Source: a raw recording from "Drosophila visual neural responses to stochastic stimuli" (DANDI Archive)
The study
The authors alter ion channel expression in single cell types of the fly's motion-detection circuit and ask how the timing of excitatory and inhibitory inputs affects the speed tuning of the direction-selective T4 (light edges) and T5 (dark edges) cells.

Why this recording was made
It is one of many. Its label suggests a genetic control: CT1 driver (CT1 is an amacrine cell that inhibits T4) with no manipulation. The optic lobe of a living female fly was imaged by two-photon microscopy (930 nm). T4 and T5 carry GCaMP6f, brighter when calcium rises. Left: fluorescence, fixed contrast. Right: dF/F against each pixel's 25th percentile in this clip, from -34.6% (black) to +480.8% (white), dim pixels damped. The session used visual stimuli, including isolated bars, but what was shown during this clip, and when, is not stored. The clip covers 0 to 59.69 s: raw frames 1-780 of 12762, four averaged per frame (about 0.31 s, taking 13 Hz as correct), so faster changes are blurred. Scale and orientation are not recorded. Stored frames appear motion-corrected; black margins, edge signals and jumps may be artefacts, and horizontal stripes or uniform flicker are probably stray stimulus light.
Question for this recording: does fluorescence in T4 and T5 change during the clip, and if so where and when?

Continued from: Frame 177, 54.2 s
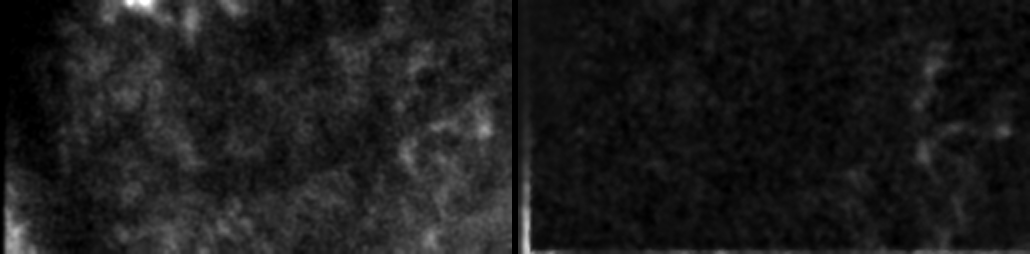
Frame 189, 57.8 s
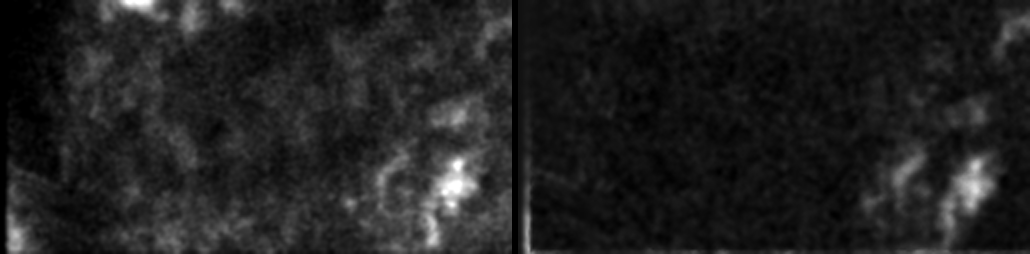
T4/T5 neurites on the side away from the bright patches leave the lull with another strong, local calcium response. Until 56.0 s the curved process and beaded chain stay dimly raised, and the process fades by 56.6 s. At 57.2 s new neurites rise weakly: a curved strand, a cluster with a tail toward the lower border, and a patch above. By 57.8 s the cluster is by far the strongest and a group near the upper border has joined, while the beaded chain is dimming. The strand and cluster brighten in place while the tissue keeps its position, so calcium entry best explains the rise.

This side also produced onsets near 9.2, 21.5, 33 and 45.2 s, so responses recur roughly every 12 s. The cluster lies where the mottled band rose at 9.2–9.8 s, so that response is probably being repeated. Other control flies also leave a lull between about 56.9 and 57.8 s of their clips. Shared timing across animals strongly favours a repeated visual stimulus, probably a moving bar or edge, over spontaneous bursts, although what was shown is unknown. No handover along the lower border is visible yet.

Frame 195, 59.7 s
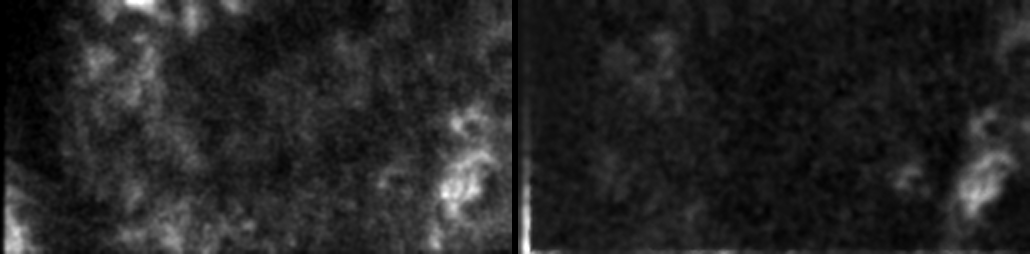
T4/T5 neurites in the strong cluster keep their calcium raised to the end of the clip, while a new response starts across the neuropil. The cluster peaks around 58.2 s and dims slowly. Its tail fades by 59.7 s, while its upper part and a small ring above gain signal from 58.5 s. This turnover suggests sustained or repeated calcium entry, with some terminals recruited as others decay, much like the long response after 21.8 s.

The curved strand nearly fades by 58.8 s, then returns weakly at 59.1 s; a second drive is possible, but slight tissue movement could contribute. A faint, scattered row toward the central neuropil appears only briefly at 58.5 s. Below and beside the bright patches, two separate groups rise at 59.4 s, and by 59.7 s only a diffuse patch beside those patches remains.

These steps repeat the order and places of 9.2–11.1 s, when a far-side band was followed by the same marginal groups and then by a sweep along the lower border. The clip therefore probably ends as another sweep in that first direction begins. Its absence so far does not weaken the case for a repeated stimulus of about 12 s; the varied patterns suggest that successive presentations differ.

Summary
T4 and T5 compare the timing of excitatory and inhibitory inputs from neighbouring visual points, so motion in a preferred direction raises their calcium. From other work, their axons map visual space within lobula plate layers of different preferred direction (PMC5582866). Here most neuropil stayed near rest while local groups of neurites responded in turn. Four sweeps crossed the tissue along the lower border, each in about two seconds. Two ran from the bright-patch end toward the far side (10.8–12.9 and 23.1–25.2 s). Two ran the opposite way and were stronger (33–35 and 45.2–47.4 s). Responses began on the far side near 9.2, 21.5, 33, 45.2 and 57.2 s, about every 12 s, and the last repeated the first step by step. Between sweeps, a central core was driven for seconds at a time (17.5–22.5 and 40.6–44 s), and one far-side chain stayed dimly raised during lulls. Four other control flies were active at similar clip times and most showed comparable sweeps, so a shared moving stimulus is by far the likeliest drive, although its record is missing. Whether CT1 shapes these responses cannot be judged from this clip.

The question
Yes, fluorescence changes, and the movie answers where and when clearly for strong local responses. The side away from the bright patches responds at 9.2–11.4, 21.5–26, 33, 45.2–45.8 and 57.2–59.7 s. The lower border follows at 11.4–12.3, 23.4–24.9, 33.5–34.8 and 45.8–47.1 s. The central neuropil responds at 15.4, 17.2–22.5 and 35–44 s, and neurites near the bright patches at 10.8–15, 23–28, 35, 44.3, 46.2–47.7 and 59.4 s. At 0.0 s none is clearly active. The answer is only partial for weak, steady signals in lulls (1–7, 26–32 and 49–57 s), where focus shift could contribute. The clip cannot separate T4 from T5, identify layers, or show what the stimulus was.

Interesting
1. Sweeps in opposite directions used different neurites. Along the lower border, sweeps of the same direction matched each other better than opposite ones, and the opposite pair mostly ran deeper in the tissue. T4/T5 groups with opposite preferred directions, perhaps in adjacent layers, could explain this; slow focus drift might contribute. Confidence is moderate. Test: present edges in each direction in random order and map each pixel's preference.

2. Activity followed a shared clock: onsets came about every 12 s, and the response at 57.2–59.7 s replayed that at 9.2–11.1 s. A stimulus set of four presentations that restarts after 48 s would fit, but only one repeat is seen. Shared timing across flies is fairly certain, the 48 s cycle less so. Test: analyse the full recording against the stimulus log.

3. Some groups responded for about a frame, while the central core and the late cluster stayed raised for seconds. Sustained or repeated drive could explain this; slow calcium clearance or movement might contribute. Confidence is moderate. Test: image faster with a structural marker during brief and prolonged stimuli.

